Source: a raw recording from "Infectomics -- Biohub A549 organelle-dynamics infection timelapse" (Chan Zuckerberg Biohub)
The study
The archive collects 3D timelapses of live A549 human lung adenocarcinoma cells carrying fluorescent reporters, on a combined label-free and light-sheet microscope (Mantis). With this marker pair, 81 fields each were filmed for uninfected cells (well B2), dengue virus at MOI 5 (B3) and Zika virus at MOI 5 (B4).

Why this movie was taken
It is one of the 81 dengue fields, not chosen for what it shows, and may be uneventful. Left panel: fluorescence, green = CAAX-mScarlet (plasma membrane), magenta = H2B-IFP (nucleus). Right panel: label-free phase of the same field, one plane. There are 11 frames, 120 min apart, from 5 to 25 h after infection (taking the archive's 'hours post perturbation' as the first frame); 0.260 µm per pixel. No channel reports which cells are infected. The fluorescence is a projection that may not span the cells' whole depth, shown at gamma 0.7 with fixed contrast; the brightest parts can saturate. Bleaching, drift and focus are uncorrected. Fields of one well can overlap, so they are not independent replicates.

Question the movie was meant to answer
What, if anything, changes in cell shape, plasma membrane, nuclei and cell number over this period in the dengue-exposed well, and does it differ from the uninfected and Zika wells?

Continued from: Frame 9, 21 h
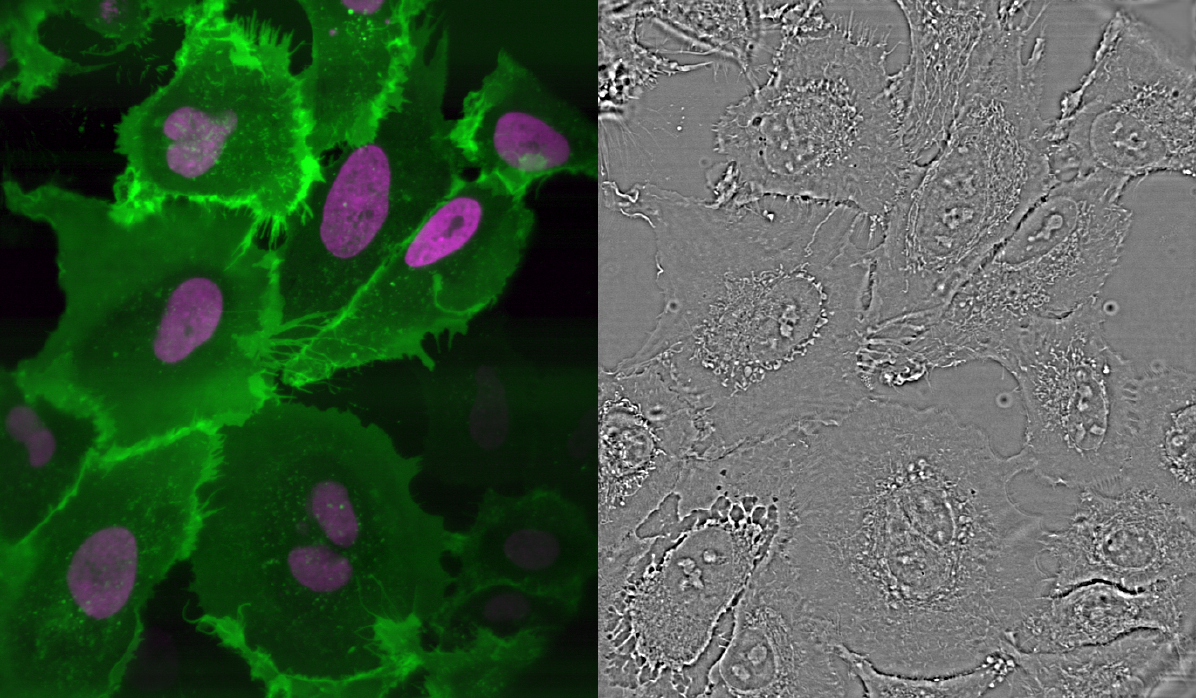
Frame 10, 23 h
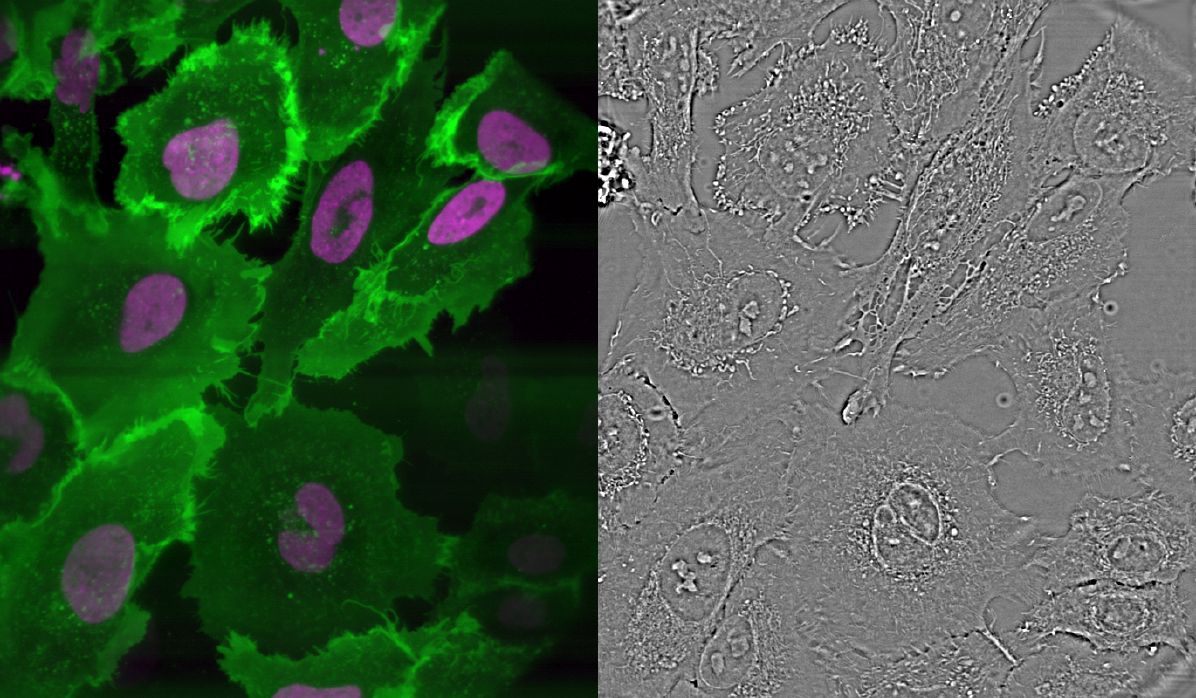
The clearest sign of possible death so far is at the upper-left edge, where small, intense H2B pieces coincide with a dense, granular clump in phase. These are probably condensed chromatin in a dying cell or its debris. Similar material lay farther up the edge at 21 h, so it may have moved in, and no link to dengue can be made.

Elsewhere, stress-like shapes reverse in some cells and appear in others. The central cell's deeply lobed nucleus has reopened into a broad, notched oval, which argues against fragmentation. The lower-left cell has lost its scalloped loops and lies flat, so those were probably transient membrane folds or contraction. The cell right of the large cell has pushed a long, ruffle-tipped process down between its neighbours, as the fibre-bearing cell beside it withdrew. A dark-edged, branched network now crosses this process in phase with no CAAX counterpart, perhaps folds or overlapping cell edges.

The binucleate cell's H2B now forms one crescent, but phase shows two separate nuclear outlines, so overlap or incomplete depth coverage is likelier than fusion. The small H2B body beside them has its own ring in phase, as a micronucleus would. The small left-hand cell's nucleus remains curved and indented.

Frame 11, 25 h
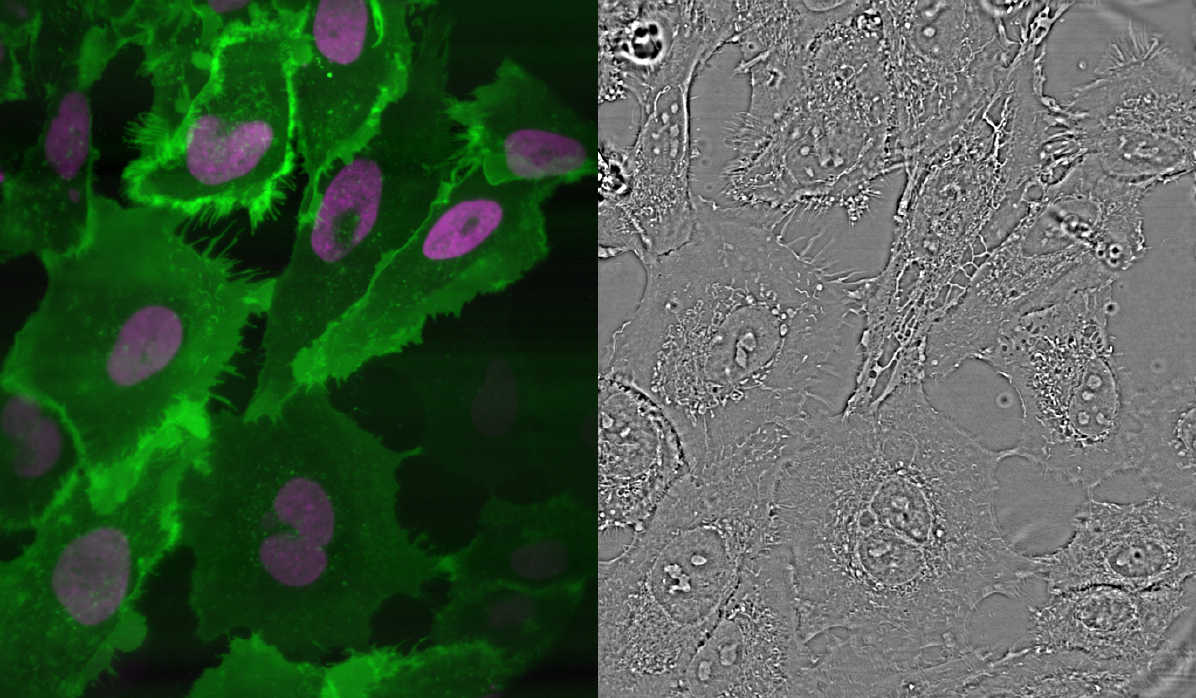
The central and large cells have pulled apart, each leaving a comb of retraction fibres along the gap where they overlapped at 23 h. The central cell has narrowed, and its H2B has a deep notch, giving a heart shape, while staying continuous and holding nucleoli in phase. Indentation under tension or by neighbouring organelles, or incomplete depth coverage, is likelier than dying.

The binucleate cell's H2B separates into two lobes again, matching two outlines in phase and further arguing against fusion, with its probable micronucleus still between them. A small H2B body lies below the upper-left nucleus, where a bud showed at 23 h. It could be a micronucleus or neighbouring debris. The condensed H2B pieces at that edge have largely left view, while two dense clumps remain in phase, so death stays probable but unassigned. The branched phase network over the elongated cell near the centre has become coarser, though its H2B stays in one oval nucleus.

By 25 h these cells have moved, divided and mostly kept intact nuclei, without a clear sustained dengue effect. Infection may be present without visible damage; in other work, A549 cells infected with dengue 2 at the same multiplicity showed no obvious morphological difference from mock at 28 h [PMC3966871].

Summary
A549 cells move by extending actin-driven lamellae and ruffles, adhering at the front and contracting at the rear, with the nucleus usually following. This field kept doing so from 5 to 25 h. The central cell went from a compact, fibre-bearing shape at 5 h to a spread cell, then narrowed and re-spread repeatedly. The large cell advanced into open ground, spreading a thin lamella by 15 h, and left retraction fibres when it parted from its neighbour by 25 h.

The cell cycle also continued. A barely labelled cell rounded at 11 h and was two cells by 13 h, which were re-spreading at 15 h. The compact pair at 5 h was plausibly new daughters. The second poorly labelled cell on the right at 17 h probably entered from the edge, because both cells were already flat with large nuclei. One cell kept two nuclei and a small, probable micronucleus from 5 to 25 h without dividing. A dense clump at the edge from 21 h, with condensed H2B pieces at 23 h, suggests one death or drifting debris. In other work dengue is releasing virions by then, but no channel shows infection here.

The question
The movie answers it partly. Shape and membrane edges changed continually (5, 11, 15, 21, 25 h), but mostly reversibly. Nuclei moved and deformed, and most stayed intact with nucleoli; the edge fragments at 23 h are the exception. Division added one cell (11 and 13 h), though traffic across the field edge prevents a reliable count. No sustained rounding, detachment or widespread death appeared by 25 h. Membrane and H2B brightness cannot be read as biology: nuclear H2B fell by about half here and in two uninfected fields alike.

Two uninfected fields also show crawling, lobed nuclei and, in one, cells rounding for mitosis, so the behaviour here is not specific to dengue. Dense, refractile clumps like dying cells are many in another dengue field and in the one Zika field compared, and few in the two uninfected fields and this one. Both virus-exposed fields already held some at 5 h, and another dengue field had few, so a well difference is only suggested. Lack of damage does not mean lack of infection: A549 cells infected with dengue 2 at the same multiplicity looked like mock cells at 28 h [PMC3966871].

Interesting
1. The central cell's H2B is lobed at 21 h, open at 23 h and heart-shaped at 25 h. The notch lies beside a dense organelle cluster in phase, and the cell changed little in breadth between 21 and 23 h, so cell contraction alone is a weak explanation. Organelle indentation, a soft lamina or incomplete depth coverage are all possible. I am moderately sure it is not fragmentation, less of cause. Faster full-depth imaging with lamin A/C staining and a myosin inhibitor would test it.

2. Bright granules around several nuclei look more prominent at 21 and 25 h. Bright fine texture rose from 5.0 to 7.1% of the phase area here between 5 and 25 h, but also from 4.7 to 7.0% and from 3.5 to 6.2% in two uninfected fields. The rise is therefore probably culture, thickness or focus rather than dengue. Organelle dyes with dengue NS3 or dsRNA staining, quantified across all three wells, would show whether a smaller viral effect hides beneath it.

3. Scalloped loops ringed the lower-left cell at 21 h and vanished by 23 h. A branched network, not matched in CAAX, crosses the elongated cell near the centre at 23 h and is coarser at 25 h. These may be transient folds, vacuoles or retracting edges of overlapping cells. Confidence is low. Minute-scale 3D imaging with a fluid-phase dye would distinguish them.

